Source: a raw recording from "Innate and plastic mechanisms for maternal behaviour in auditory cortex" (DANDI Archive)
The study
Mouse pups away from the nest emit ultrasonic distress calls, and virgin females can learn to retrieve them while co-housed with a mother and litter. The authors image calcium in excitatory or inhibitory neurons of the auditory cortex of female mice during tones, pup calls and calls changed in tempo, and ask what is innate and what depends on experience.

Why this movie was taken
It is one of many recordings, made to compare sound responses before and after co-housing; it was not chosen for what it shows and may be uneventful. Mouse NV32 (C57BL/6), a pup-naive virgin female, is at baseline. In vivo two-photon imaging of a calcium indicator (not named) in excitatory neurons; a cell brightens as calcium rises with firing. One grey panel. Pure tones in half-octave steps were played, but sound times are not stored. The clip lasts 58.62 s (230 frames, about 0.26 s apart), from raw frames 615-848 of 1450. A 5-frame running mean (1.3 s) and slight smoothing blur brief events; fine flicker is photon noise. Motion and bleaching are not corrected. Contrast is fixed; scale is not recorded; the picture may be rotated or mirrored.

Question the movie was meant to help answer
Do excitatory neurons in the auditory cortex of a pup-naive female change in calcium while tones are played, and if so, which cells and when?

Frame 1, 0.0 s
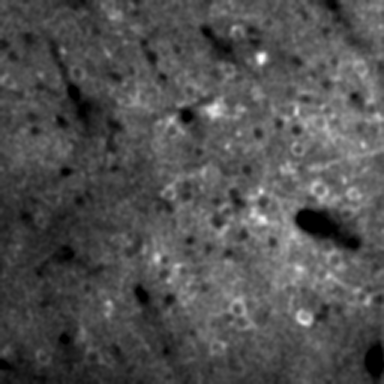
The excitatory neurons of this pup-naive female's auditory cortex sit in a dense felt of their own dendrites and axons, the neuropil, which carries the indicator and gives the diffuse grey glow. The indicator fills cytoplasm and mostly stays out of the nucleus, so many cell bodies appear as rings with dark centres. Small dark round gaps are probably cells without indicator, such as inhibitory neurons and glia, or small vessels in cross-section. The larger dark trunks, including the thick one among the ring cells, are blood vessels, whose plasma and red cells carry no indicator.

Normally, tone-driven input from the auditory thalamus and neighbouring cortex depolarises these neurons. Spikes open voltage-gated calcium channels, and the indicator brightens, then fades over about a second as calcium is pumped out. In other work on mouse auditory cortex, nearby neurons often prefer different frequencies and many fire sparsely, so half-octave tones should recruit scattered cells, some unreliably.

At this moment most somata are dim. One thick, bright ring below the large vessel and a compact bright body in the upper part of the field stand out. They may be firing, or may simply hold more indicator; only change over time can separate these.

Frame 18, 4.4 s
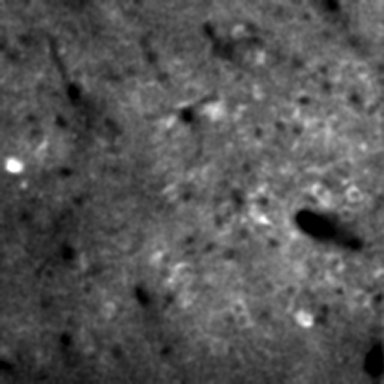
Several excitatory neurons raise their calcium within about half a second of one another, so firing is sparse but not strictly one cell at a time. While the tissue is sharply in focus, a soma at the far-side edge beyond the large vessel climbs from about 0.3 s and is intense by 1.0 s. A left-side soma that was indistinguishable from neuropil becomes a bright ring, peaks near 2.0 s and has nearly faded by 2.8 s. A tiny spot in the lower centre, perhaps a process, is already bright by 0.8 s. These rises and falls fit short bursts of spikes followed by calcium clearance, and their near-coincidence could mean shared input or chance. The compact upper body dims early, so it was probably caught in a decaying transient, whereas the thick ring stays bright and may simply hold more indicator.

Another far-left soma brightens from 3.6 s and is intense by 4.4 s. Rings and a long process blur out elsewhere at the same time, suggesting brain movement, so a shift in depth may contribute to this rise. Without sound times, none of these events can be tied to a tone.

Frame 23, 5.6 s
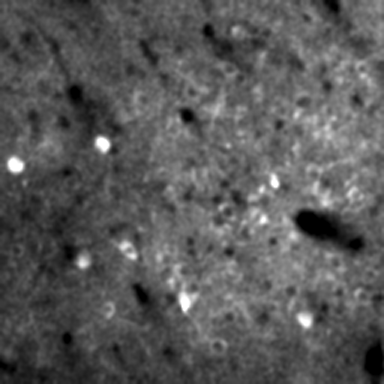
A larger group of excitatory neurons now raises calcium within about a second. A soma below the thin upper-left vessel and another beside a small dark gap at lower left begin to brighten at 4.6 s. By 5.4 s an oval cell with a dark nucleus, a wedge-shaped lower-centre soma with fine processes, and a small body among the rings near the large vessel have joined them. The running mean stretches abrupt onsets, so each ramp could hide a brief burst of spikes.

Shared input, perhaps from a tone, could recruit these scattered cells while their neighbours stay dim, but so could spontaneous network activity. The imaged plane moves at the same time: by 5.6 s fine rings sharpen again, but at a different depth from the opening seconds, and the angular and compact upper bodies have faded. Some of the recruited cells may therefore have been brought into view by the shift, which exaggerates their rises and makes them look more synchronous. The far-left soma stays intense while the plane changes, making real calcium elevation more likely there than a depth shift alone.

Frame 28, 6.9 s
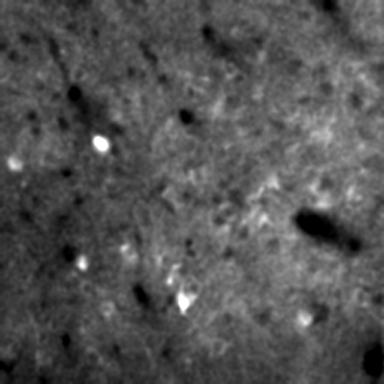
The recruited excitatory neurons now part ways: some keep their calcium high while others lose signal. The soma below the thin upper-left vessel and the wedge-shaped lower-centre cell stay intense throughout, so they are probably still firing or clearing a large calcium load. The lower-left soma by the dark gap brightens further and looks more compact. The oval cell peaks at about 6.1 to 6.4 s and is faint by 6.9 s, while the small body near the large vessel also fades.

The far-left soma holds until about 6.4 s, then drops quickly. It was intense during the earlier blur, so calcium clearance is a plausible cause.

Fine rings across the field dissolve from 6.4 s, however, so the brain has probably shifted in depth again, and some fading cells may simply be leaving focus. The thick ring below the large vessel dims as its neighbouring dark gap widens, which suits such a shift and leaves its activity unresolved.

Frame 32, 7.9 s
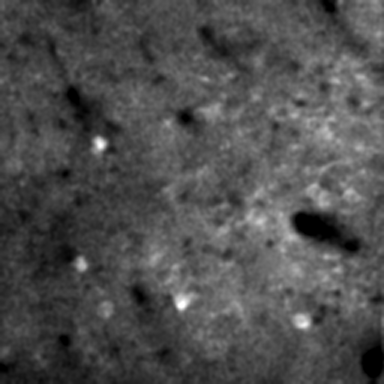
The group of excitatory neurons recruited around 5 s is now winding down, with no new soma clearly joining, so calcium is probably being pumped out faster than spikes bring it in. The far-left soma sinks into the neuropil by about 7.7 s. The soma below the thin vessel, the wedge-shaped cell and the lower-left soma dim more gradually and are still visible at 7.9 s. The slower decay suits a larger calcium load or some continued firing, and the cell below the vessel was bright enough to saturate the display, which could hide when its decline began.

Depth drift still contributes: a curved process emerges above the large vessel while a small ring left of the wedge cell dissolves. The thick ring below that vessel moves against the trend, brightening as its neighbouring dark gap shrinks. That reverses its earlier dimming and favours refocusing over firing. Its recovery also argues that the fading elsewhere is not a uniform loss of signal.

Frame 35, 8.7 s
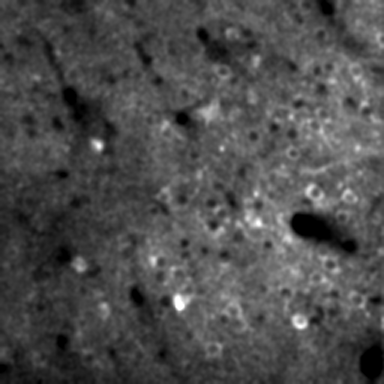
The brain settles back toward its earlier depth, and this helps test which cells are really losing calcium. Within about 0.8 s, dark nuclei and thin cytoplasmic rims re-emerge together around many excitatory neurons, including the pair above the large vessel. The whole field also slides slightly sideways. Dozens of rings appearing in step, with nuclei darkening as rims brighten, fits refocusing better than a shared burst of firing, so no new tone-like response is evident.

Against that sharpening, the lower-left soma beside the dark gap keeps dimming and the soma below the thin vessel shrinks and fades, so calcium clearance probably continues there, although a tilted shift could carry them out of focus. The wedge-shaped cell instead becomes more intense, so its dimming in my last note was probably partly defocus; it may still hold high calcium or be firing again. The angular body beside the upper dark gap strengthens modestly, too little to separate from refocusing.

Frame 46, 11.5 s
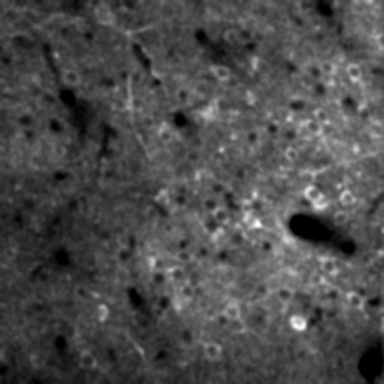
The wedge-shaped lower-centre neuron now gives the clearest sign of calcium clearance. It fades steadily from about 9.2 s and is well down toward neuropil level by 11.5 s, while rings to its right and the dark gap beside it stay recognisable. Its slow decline, after several seconds of high signal, suggests firing has slowed or stopped and pumps are removing the remaining calcium.

The left-side cells are harder to read. The lower-left soma is barely visible by 9.2 s and the one below the thin vessel by about 10.2 s, continuing declines that began before the tissue refocused. A dark vessel branch emerges beside the latter as it fades, so the left side was probably still settling in depth and clearance may explain only part of the loss.

Between 11.0 and 11.5 s, thin branching neurites appear at upper left and the dim body among them starts to brighten. Rings and vessels have held still since about 9.7 s, so a calcium rise in a neuron's processes is more likely than refocusing. A body joining the pair above the large vessel by about 10.2 s could be either.

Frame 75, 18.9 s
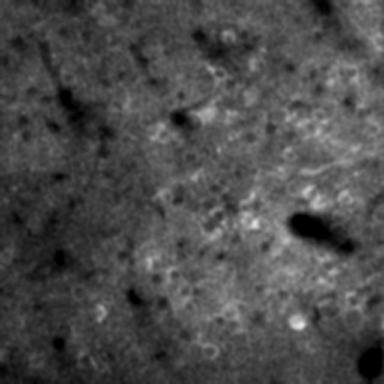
The wedge-shaped lower-centre neuron appears to fire again, giving strong evidence of a real calcium event. It is near neuropil level at 12.8 s, brightens by 14.1 s, stays intense through 16.4 s, has lost about half its rise by 17.7 s and nears neuropil level by 18.9 s. The surrounding rings and dark gaps stay sharp until about 18.4 s, so depth drift is an unlikely cause. A plateau of over 2 s suggests repeated spikes rather than one brief burst, though the running mean and a slow indicator would lengthen it. A second episode in the same cell fits either a recurring input or spontaneous firing.

The upper-left neurites peak near 12.3 s and vanish by 14.1 s, and the dim body among them rises and falls with them. All this happens in the steadiest stretch so far, so a brief calcium rise in a neuron and its dendrites is the better explanation. A thin lower-left process fades over the same time. A diffuse far-left patch brightens weakly from about 14 to 16.5 s.

By 18.9 s rings blur together across the field, so the brain has probably moved in depth again, and the accompanying dimming is not evidence of reduced firing.

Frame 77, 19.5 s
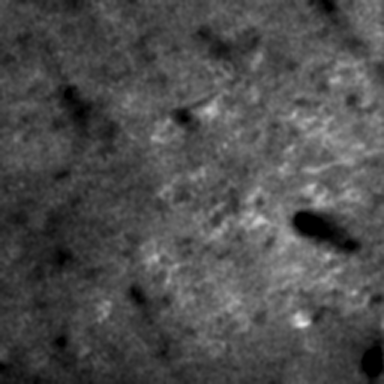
The tissue itself is moving, and no excitatory neuron shows a calcium rise that stands out from that motion. Over about 0.6 s the large vessel, the vessel at the field's edge and the surrounding cells slide together, while cell bodies smear along the same slant. Part of the lost sharpness is therefore sideways motion blended by the running mean, which my last note put down to depth alone. Depth probably changes too, because the thin arm of the upper-left vessel and the ring beside the uppermost dark vessel nearly vanish while the curved process above the large vessel persists. A body movement or breathing could push the brain this way, but the frames cannot show which.

The thick ring below the large vessel shrinks as the neighbouring dark gap widens, repeating its behaviour around 6.9 s. That pairing again favours a shifting focal plane over a change in firing. The body beside the upper dark gap stays bright, with no clear calcium change.

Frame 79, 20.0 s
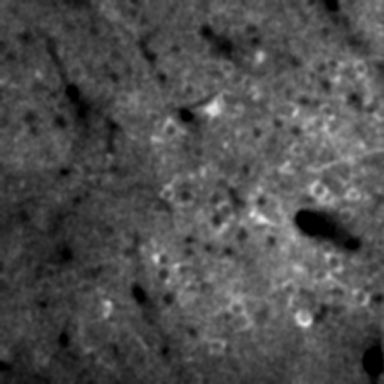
The cortex comes to rest after the movement, and nothing suggests the excitatory neurons fired together. Between 19.5 and 20.0 s, slanted smears resolve into separate rims around dark nuclei across the whole field, and the thin arm of the upper-left vessel returns with them. Vessels carry no indicator, so their simultaneous sharpening points to recovered focus, not a calcium rise. The tissue has slid back close to its position in the first seconds of the clip, not to where it sat from 9 to 18 s. The running mean sheds displaced frames gradually, so it may have settled slightly earlier than it appears.

The angular body beside the upper dark gap and the compact upper body gain the most brightness, and a tapering soma next to the large vessel gains less. The ring beside the uppermost vessel is meanwhile lost. A return to the earlier plane, with blurred light concentrated back into each cell, would explain this exchange, so firing is possible but unproven. The thick ring again shows a dark nucleus inside a bright rim; its persistence through this disturbance still fits high indicator content, although sustained activity cannot be excluded.

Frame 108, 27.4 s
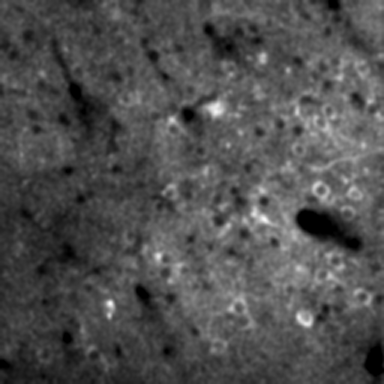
Excitatory neurons stay mostly quiet, and the clearest candidate for firing is a soma at lower left, near a dark vessel gap. It is weak from 22.5 to 26.6 s, then compact and intense by 27.4 s. Neighbouring vessels and many rings elsewhere are already sharp at 26.1 s and barely change, so a calcium rise is more likely than refocusing. This is not the lower-left cell that brightened near 5 s; that one lay beside a different gap, and both were visible at 8.7 s.

Two smaller signals come and go together near 22 s: a spot among the lower-centre somata, in the same place as the one that flashed near 1 s, and one just above the long process on the far side of the field. Each lasts little more than a second, so they may be short calcium rises in small processes, although structures passing through focus cannot be ruled out.

Many rims soften at 22.5 to 23.6 s and return together from 24.8 s, including the pair above the large vessel, which fits another depth excursion. The angular body recovers alongside them, so its changes need no firing.

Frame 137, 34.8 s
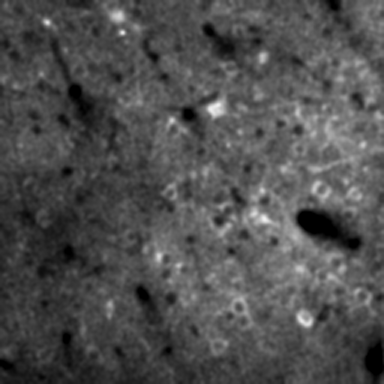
Excitatory neurons are still firing sparsely, but part of one arbor now seems to light up as a unit. At upper left, thin neurites emerge by 32.3 s and form a bright, beaded, branching path around a compact body at 33.5 s. By 34.8 s the branches have mostly gone, while the body and two spots remain bright. A calcium rise in a cell and its processes would explain this: thin branches have more membrane per volume, so they usually clear calcium faster than a soma. That the branches belong to this body is a guess. Neighbouring vessels and rings elsewhere are already recognisable before the rise, and neurites flared here near 11 s, so activity is favoured. Some far-side rings soften by 34.8 s, so defocus may contribute to the loss.

The lower-left soma stays intense at 28.7 s and fades sharply by 29.9 s with its surroundings in focus, supporting a real transient ending in clearance. The angular body brightens modestly from 33.5 s, possibly firing.

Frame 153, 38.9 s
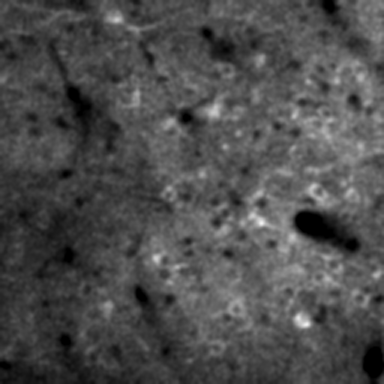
The upper-left neuron's calcium flares a second time, and then the imaged plane of the cortex moves. From 35.3 to 36.3 s the branching neurites and the thin process below them return together with a brighter body, while neighbouring rings and vessels stay put. This supports the reading at 33.5 s of an arbor lighting up as a unit. From about 36.6 s the plane shifts: rings soften, and the body dims to about half its brightness by 38.4 s as the branches are lost, so depth contributes to that decline. At 38.9 s both branches and body begin to brighten again as the plane swings back, which leaves calcium and depth mixed.

The angular body beside the upper dark gap is dim near 36.3 s, strongest near 37.9 s and faint again at 38.9 s. It follows the plane, so its changes need no firing.

A long process leading from near the lower-left soma stands out at 37.6 s and is nearly gone by 38.9 s, with a small rise in that soma. It could be a dendrite carrying a brief calcium rise, but another process beside the large vessel brightens at the same time, so shared refocusing is as likely. The far-side edge soma begins to rise from about 38.4 s.

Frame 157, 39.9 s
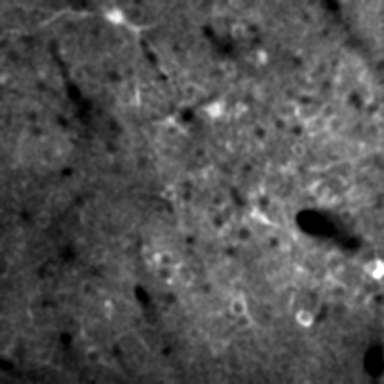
An excitatory neuron at the far-side edge, beyond the narrow end of the large vessel, gives the strongest candidate for firing in this interval. It is a faint ring at 38.9 s, a brighter ring with a dark nucleus at 39.2 s, and saturates the display by 39.7 to 39.9 s. The running mean would stretch an abrupt calcium step into such a ramp, so a spike burst is likely. A ring just below it fades meanwhile, so uniform brightening cannot explain the rise. This is the same cell that was intense near 1 to 2 s.

The focal plane is still shifting, however. The pair above the large vessel dissolves, the tapering soma nearby becomes an elongated body with a process, and the thick ring changes from a filled body to a thin rim around its nucleus, as expected when the plane moves toward a cell's middle.

The upper-left body nearly doubles its brightness with its branches visible, overtaking its level at 33 s. This fits another calcium rise in the same neuron, although the depth change may add to it and to the angular body's rise.

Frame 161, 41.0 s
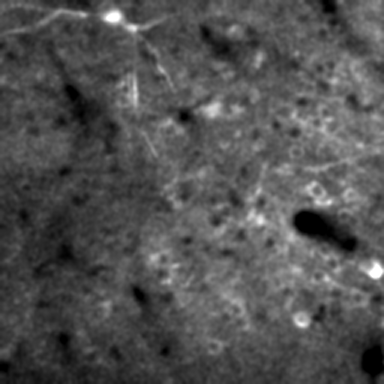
The imaged plane swings back through the cortex, and most excitatory neurons change appearance with it rather than by firing. Rings blur at 40.4 s, then the pair above the large vessel re-forms around dark nuclei by 41.0 s. The thick ring goes from an open rim to a paler-centred disc, while the tapering soma loses its tail and gains an upward process, so each cell is being cut at a different level.

The far-side edge soma stays intense throughout the blur, which strengthens the case for real calcium elevation, probably continued firing or slow clearance.

At upper left, branches brighten and lengthen from 40.7 s and run almost continuously to the compact body, which now saturates the display. The same side branches, vertical process and oblique process had lit up together near 33 s, when the plane was steady, so renewed firing of one neuron and its dendrites is the likelier cause. The descending branch runs alongside a dark vessel segment and its glow partly fills it, as it also did near 33 s. The blur at 40.4 s means that depth change may still add to the rise.

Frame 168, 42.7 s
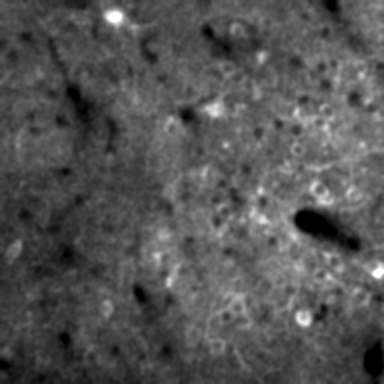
The upper-left neuron's branches lose their signal while its body stays intense, much as they did after 33 s. The side branches and vertical process peak at 41.5 to 41.7 s and are nearly gone by 42.7 s, a flare of about 1.5 to 2 s, the same length as when the plane was steady. Faster calcium decay in dendrites than in the soma is known from layer 5 neurons of mouse visual cortex (PMC6974354) and would explain this. At 42.0 s the descending branch and the dark vessel segment beside it are both visible, and the branch then fades while the vessel remains. The body saturates the display, so its own decline would be hidden.

The plane also moves from about 42.2 s, which probably removes some of the thin neurites too. Other cells are being cut at new levels: a small ring forms beside the upper dark gap, and a pale oval soma appears at far left from about 42.0 s, where the left-side soma had fired near 1 to 2 s. It could be firing, but its timing fits the shift. The angular body dips at 42.0 s and recovers, again without needing spikes. The far-side edge soma remains very bright, so its calcium may still be high, with no new burst evident.

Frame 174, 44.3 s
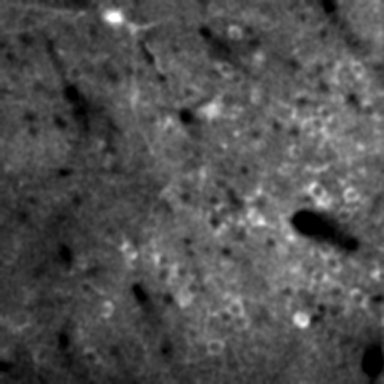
The far-side edge soma appears to end its long calcium episode. It saturates the display until 43.0 s, shrinks and dims through 43.5 s, and by 44.3 s is a faint ring. Nearby rings sharpen again at 44.3 s, including the pair above the large vessel, but this soma does not regain its brightness. It also stayed intense through the blur around 40.4 s, so its spiking has probably stopped and pumps are clearing calcium after more than 3 s of high signal.

A depth shift begins at the same time, so it may contribute. The pale far-left soma vanishes by about 43.5 s. From 43.3 s a small pair of bodies emerges above the lower-left vessel gap, where the oval cell had fired near 6 s, and the wedge cell and the soma beside the lower-left dark gap brighten weakly with it. These cells could be firing together again, but they also appeared during the earlier depth excursion, so a partial return to that plane is as likely. The upper-left neurites reappear weakly by 44.3 s beside a body still at the display's ceiling, where a small calcium rise in it would not show.

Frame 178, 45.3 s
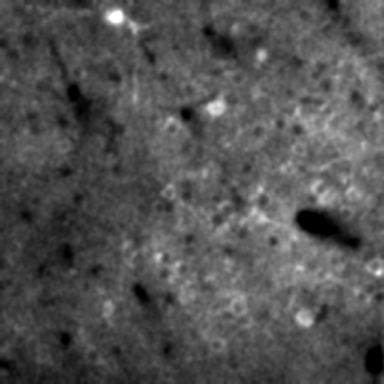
The imaged plane moves to yet another depth, so most excitatory neurons are being cut at new levels rather than changing their calcium. Rings soften around 44.8 s, and a different set resolves by 45.1 to 45.3 s. A small ring with a dark nucleus forms in the centre of the field, while the pair of bodies above the lower-left vessel gap is lost. The tapering soma regains a thin process toward the large vessel, and the thick ring becomes a broader, paler disc.

Two cells gain signal. The angular body rounds into a bright soma, and a small body near the uppermost vessel becomes compact and bright as the ring beside that vessel fades. Firing could contribute, but reshaping and exchange favour depth.

The far-side edge soma partly recovers as a ring with a bright lower rim from 44.8 s, while the ring below it dissolves. This weakens my claim that its earlier fading was mainly calcium clearance; defocus probably contributed, although renewed firing is possible.

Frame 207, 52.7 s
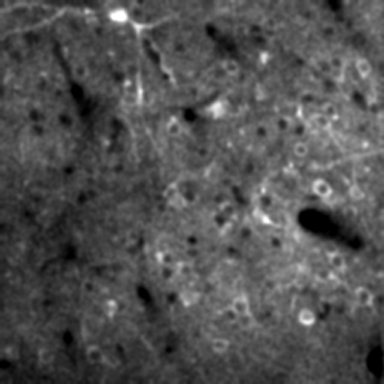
The compact upper-left neuron now fires, with calcium rising through its whole arbor. Its body fades from 45.3 s and is duller by 51.5 s, then saturates by 52.7 s as long branches light up on both sides and below. Rings and vessels are sharp at both times, and the descending neurite glows beside a vessel branch that is still visible, so refocusing alone is unlikely. The same branches flared near 12, 33 and 41.5 s, which marks this as a repeatedly active neuron. Spikes spreading back into the dendrites probably opened calcium channels there, as known from other neurons.

Other cells fire first. The tiny lower-centre spot, the far-side edge soma and the far-left soma rise in that order between about 46.1 and 47.1 s, the same three that rose together near 1 s. The spot is back to its earlier level by 48.6 s, the far-left soma falls sharply from 48.1 s and the edge soma is nearly lost by 51.5 s. Their repetition hints at shared input, but two occasions could be chance. The compact upper body then brightens, peaking at 50.4 s, and the lower-left soma brightens briefly near 51.5 s. Without sound times, tone-driven and spontaneous firing remain inseparable.

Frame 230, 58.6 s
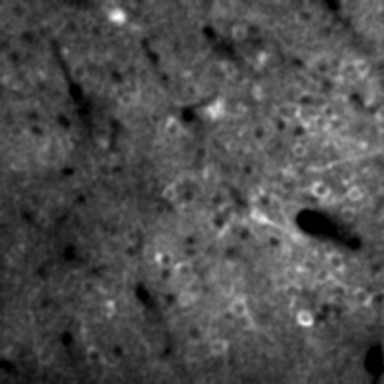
Two scattered excitatory neurons fire in overlapping episodes while most of their neighbours stay steady. The soma below the thin upper-left vessel leads slightly: at 53.8 s it has made about three quarters of its rise and the wedge-shaped lower-centre cell less than half. Both are intense at 54.8 s, then fade with a shoulder near 56 s, reaching near neuropil level by 58.6 s. Nearby rings and vessels remain recognisable throughout, so spikes followed by calcium clearance explain this better than depth drift. The same two cells rose near 5 s, when the soma below the vessel also led by about one frame, 0.3 s. That hints at shared input, perhaps from a tone, although so short a lag hardly fixes the order. The soma beside the lower-left dark gap, another member of that group, brightens weakly with them. The wedge cell also fired without this partner around 14 to 16 s, so chance overlap remains possible.

The upper-left neuron's branches persist at 53.8 s but are gone by 54.8 s, while its body stays bright and dims only slowly. Faster clearance in thin dendrites fits, as at 33 and 41.5 s, although vessel segments sharpen beside them, so a depth shift may contribute. The tapering soma's renewed process and the thick ring's open rim at 58.6 s also suggest a different plane.

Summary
Excitatory neurons brighten when spikes let calcium in and fade as it is pumped out. Here most stay dim while scattered cells fire in episodes lasting seconds. A far-side edge soma, a left-side soma and a tiny lower-centre spot rise together near 1 s and again at about 46–47 s; the edge soma is also intense at 39.5–43 s. A larger group rises from about 4.6 s, including the soma below the thin upper-left vessel and the wedge-shaped lower-centre cell, and fades by about 12 s. The wedge cell fires again at 14–16 s and both at about 54–55 s. A lower-left soma fires at 27–29 s and briefly near 51.5 s.

The upper-left neuron flares repeatedly: its branches light up near 12, 33, 36, 41.5 and 53 s, each time for only 1–2 s. Its body brightens with them and fades more slowly, so by 58.6 s only the body is bright.

Brain movement, strongest at 4.5–8.5 s and 19–20 s and frequent at 37–46 s, explains many other changes. The depth reached at 5–8 s was not fully revisited.

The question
The movie answers partly. Yes, some excitatory neurons change in calcium during the recording. The clearest cases are the wedge cell (about 5–12, 14–16 and 54–57 s), the soma below the thin vessel (about 5–10 and 54–57 s), the edge soma (about 1–2, 39–43 and 46–50 s), the lower-left soma (27–29 s) and the upper-left neuron. The wedge cell at 14–16 s and the upper-left neuron near 12 and 33 s best exclude depth drift, because the surroundings held still. The group near 5 s is less secure, because the plane shifted as it rose. Whether tones caused any of this cannot be answered, because sound times are missing. Nor does one baseline clip say what co-housing changes.

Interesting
1. Two sets of cells were active together twice: the edge soma, left-side soma and tiny spot near 1 and 47 s, and the soma below the thin vessel with the wedge cell near 5 and 54 s. They may share input, perhaps a repeated tone, but the edge and wedge cells also fired without their partners. The lag between the second pair is about one frame, so its order means little. Confidence is low. Testing needs sound times and correlations across the full recording against shuffled data.

2. The upper-left neuron's branches flared and faded as one tree while the rest of the field did not follow, so I am confident of a real calcium rise. That the branches belong to the compact body is likely but not traced. Their brief signal beside a lingering body fits the faster dendritic kinetics seen in mouse visual cortex (PMC6974354), though depth shifts after 36 s and display saturation blur the comparison. Faster imaging at several depths with a calcium-insensitive marker would separate these.

3. Movement at 37–46 s overlapped one long episode of the edge soma. Body movement or arousal could drive this cell, but it also fired near 1–2 s with little movement and stayed quiet through the large movement at 19 s, so coincidence is quite possible. Confidence is low. Body and pupil video with motion-corrected imaging, in silence and during tones, would test it.

